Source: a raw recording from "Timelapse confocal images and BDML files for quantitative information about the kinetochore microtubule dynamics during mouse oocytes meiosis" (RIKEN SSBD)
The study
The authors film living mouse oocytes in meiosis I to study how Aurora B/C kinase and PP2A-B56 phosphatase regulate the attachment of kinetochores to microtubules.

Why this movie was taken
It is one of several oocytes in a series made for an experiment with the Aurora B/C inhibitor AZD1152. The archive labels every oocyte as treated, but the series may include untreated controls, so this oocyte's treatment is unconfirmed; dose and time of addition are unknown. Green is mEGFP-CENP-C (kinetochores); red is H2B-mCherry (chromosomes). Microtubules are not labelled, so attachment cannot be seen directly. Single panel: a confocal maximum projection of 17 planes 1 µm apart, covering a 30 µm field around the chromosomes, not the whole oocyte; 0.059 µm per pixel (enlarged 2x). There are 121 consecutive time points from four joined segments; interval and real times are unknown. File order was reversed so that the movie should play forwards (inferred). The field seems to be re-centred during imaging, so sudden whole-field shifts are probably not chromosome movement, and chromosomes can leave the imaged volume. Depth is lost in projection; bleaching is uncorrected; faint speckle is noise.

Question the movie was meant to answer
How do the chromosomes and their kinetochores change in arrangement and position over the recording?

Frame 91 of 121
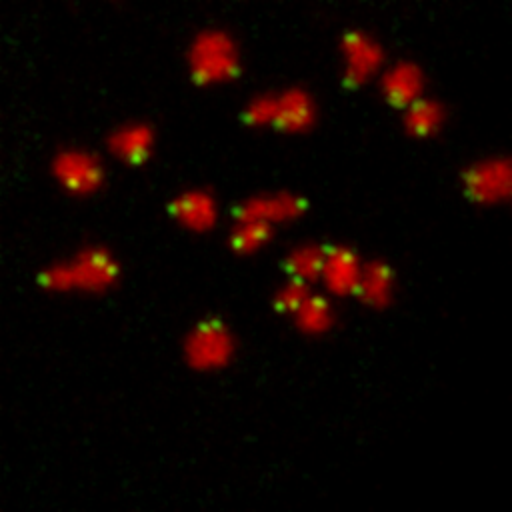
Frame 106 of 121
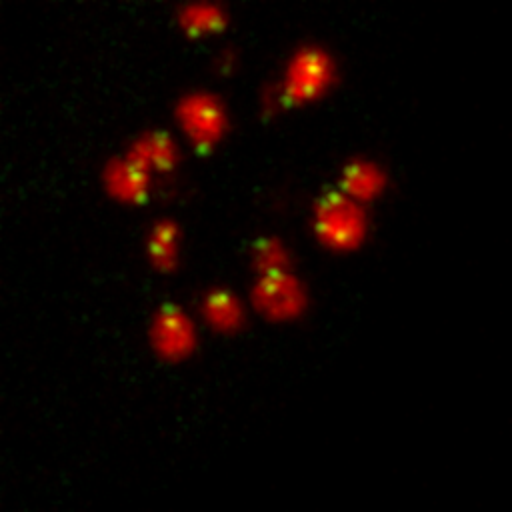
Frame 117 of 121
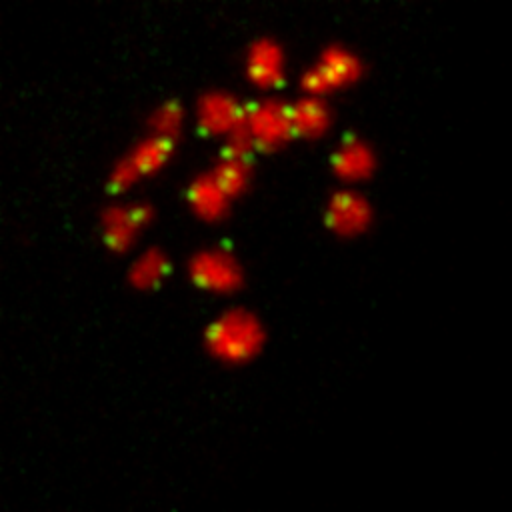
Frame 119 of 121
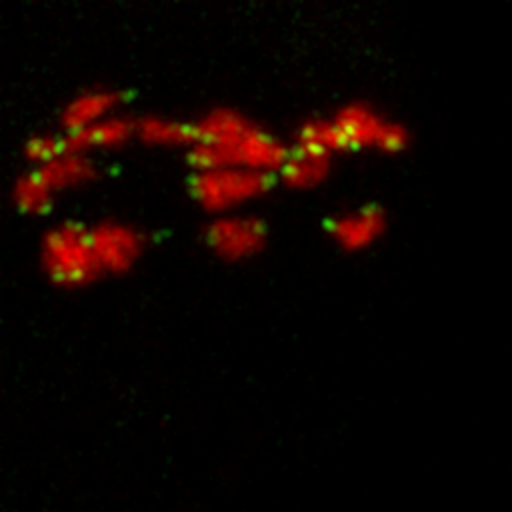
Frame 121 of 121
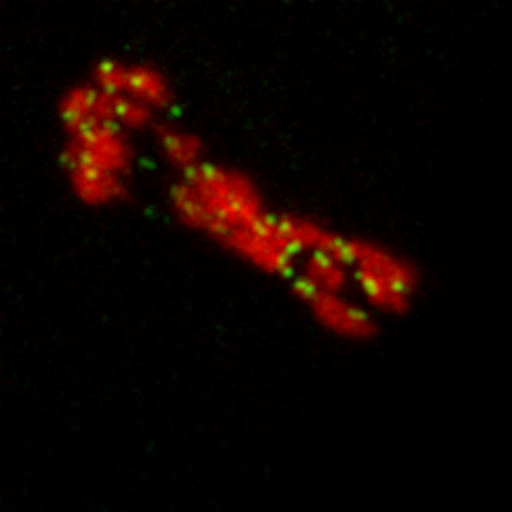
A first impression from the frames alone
A dispersed bivalent set becomes a narrow axial array within one frame step, possibly late bipolarisation rather than anaphase. Seen: up to frame 118 the bivalents are compact and spread over about 13 by 20 µm with mixed kinetochore axes. At frame 119 they form an array of about 11.5 by 24 µm with several bivalents stretched along it, narrowing to about 9 µm by frame 121. No plate comes before this. Known: mouse oocyte spindles begin as apolar microtubule balls and later become bipolar. Inference: besides early anaphase, a spindle that stayed apolar may have bipolarised and elongated late, putting most bivalents under axial tension at once. Central bivalents still have CENP-C at both ends, which fits that reading at least as well as homologue separation. A turn of the spindle into view or a time gap between joined segments must be excluded first.

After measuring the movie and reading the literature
Scattered egg chromosomes stream together: probably early, disordered division
In this mouse egg cell the scattered chromosome pairs are drawn into one long stream within a few frames, probably because the cell began its first meiotic division early and without lining them up, but this film stops too soon to show it and the reading rests on one similar cell that was filmed for longer.

First, the limits. L14 ends three frames into the event, so homologue separation is not shown in it; no microtubules, cyclin B or securin were imaged; depth, timestamps and drug treatment are unavailable. No tool calls remained for further tests.

Mouse oocytes in meiosis I normally turn a ball-shaped spindle into a bipolar one, gather stretched chromosome pairs (bivalents) on a plate, then pull homologues apart. L14 forms no plate. At frames 118-119 most scattered bivalents are drawn into a stream along one axis.

The change is real: 19.8 x 12.9 µm (f118) becomes 22.7 x 11.1 (f119) and 23.2 x 8.3 (f121), and orientational order rises from 0.17 to 0.32 against an earlier median of 0.06. Abruptness is overstated, since width falls from about f112, and normal separation in L6 and L8 takes one or two frames. Projection could mimic narrowing if a sheet turned edge-on, but would not make bivalents lie along its long side; a time gap cannot be fully excluded.

Streaming without a plate occurs in 2 of 4 oocytes (L14, L12). In both it starts about 108-111 frames after nuclear collapse, while separation in both plate-forming oocytes starts after about 137-140. L12 runs on: the stream becomes two bridged masses, recoils into one, re-elongates and releases one pair of pieces of 2.9-4.5 µm2, against 4.9-11 µm2 for earlier isolated bivalents and 3.8-5.8 µm2 for single pieces after separation in L8. This suggests anaphase with failed cytokinesis, in 1 oocyte.

Several measurements cut the other way. The pair was one bivalent-sized object at f145, so separation is dated only to by f146. Dim CENP-C during recoil coincides with lower red signal, so defocus may contribute. L12 chromosome axes already lay near the set axis before streaming. L6 also narrows when it becomes bipolar, so narrowing does not distinguish bipolarisation from anaphase; the better evidence is that L6 bivalents come to lie across the set and L14 bivalents along it.

I therefore put early unaligned anaphase at about 70% and late bipolarisation alone at about 18%. Cause is untested. If the treatment is as labelled, the outcome is already published: misaligned univalents, cytokinesis failure and retracted polar bodies for dominant-negative AURKC, likened to ZM447439 and AZD1152 (PMC3937256; also PMC4534787). MPS1 inhibition likewise gives premature spindle elongation that can hide a bipolarisation defect (PMC12214816). What is left is a frame-by-frame description in two oocytes. The likely source paper could not be read. Low interest.

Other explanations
(a) Late bipolarisation without anaphase (first reader), about 18%. For: L14 had no shared projected axis before (S 0.02-0.10 in f105-116); CENP-C stays at both ends of central bivalents; bipolarisation stretches bivalents (PMC12457643); in L6 too the set narrows as order rises (sd 5.9/4.4 at f51 to 5.4/2.4 at f76), so narrowing alone does not separate the readings. Against: in L6 bipolarisation is gradual (about f50-75) and bivalents end up lying across the set (seen in a check, measured at 74-88 degrees only for f139-147), whereas in L14 they lie along it; L12 had partial shared order and two-ended bivalents well before its event. My earlier statement that the L6 set widens was wrong. (b) Anaphase-type elongation acting on a poorly bipolar spindle: counted within the best explanation; not separable here. (c) Rotation of a sheet into view, about 6%: could give narrowing, but not bivalents turning parallel to the long side; not excluded in 3D. (d) Time gap or splice, about 6%: intensity and spot count are continuous and no join is expected at 118/119, but there are no timestamps. (e) Wrong frame order: rejected, nuclear stage comes first in 4 of 4.

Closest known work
Nearest opened: PMC3937256 (passages read). Dominant-negative AURKC disrupts AURKB and AURKC and gives misaligned univalents and cytokinesis failure at MI, with polar bodies begun then retracted, stated to be identical to / reminiscent of ZM447439 and AZD1152; 10 µM ZM447439 bypasses the checkpoint. Same: misalignment, exit without alignment, and (L12 only) recoil and small pieces. Left as new: only the frame-by-frame description of streaming, in 2 oocytes of unconfirmed treatment. PMC4534787 (passages read): review, misalignment, premature segregation, failed cytokinesis with kinase-dead Aurora-C, partly reproduced by high ZM447439/AZD1152. PMC12214816 (passages read): MPS1 inhibition gives premature anaphase spindle elongation, which may mask a bipolarisation defect; same ambiguity, different kinase, microtubules labelled. PMC12457643 (passages read): Kif11 haploinsufficiency impairs spindle elongation and delays or blocks anaphase; here the event is early. PMC11461192 (passages read): knockouts undergo cytokinesis despite severe misalignment. PMC8590096 (seen in a check, not opened): AURKB and checkpoint integrity.

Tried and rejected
Splice test by frame correlation and background: 118/119 is the lowest, but normal anaphase frames are as low, so it neither shows nor excludes a join. Homologue separation in L12 from one stretched strand at f122-125: rejected, probably two overlapping bivalents. Using S or narrowing alone as a mark of anaphase: rejected, the L6 plate has equal S and L6 also narrows on bipolarising. Bivalent lengths in L14 f118-121: not measured, too much overlap. L12 length at f120-131 is a lower bound because part of the set leaves the field. PMC2995614 and PMC3421190 are not in the open collection.

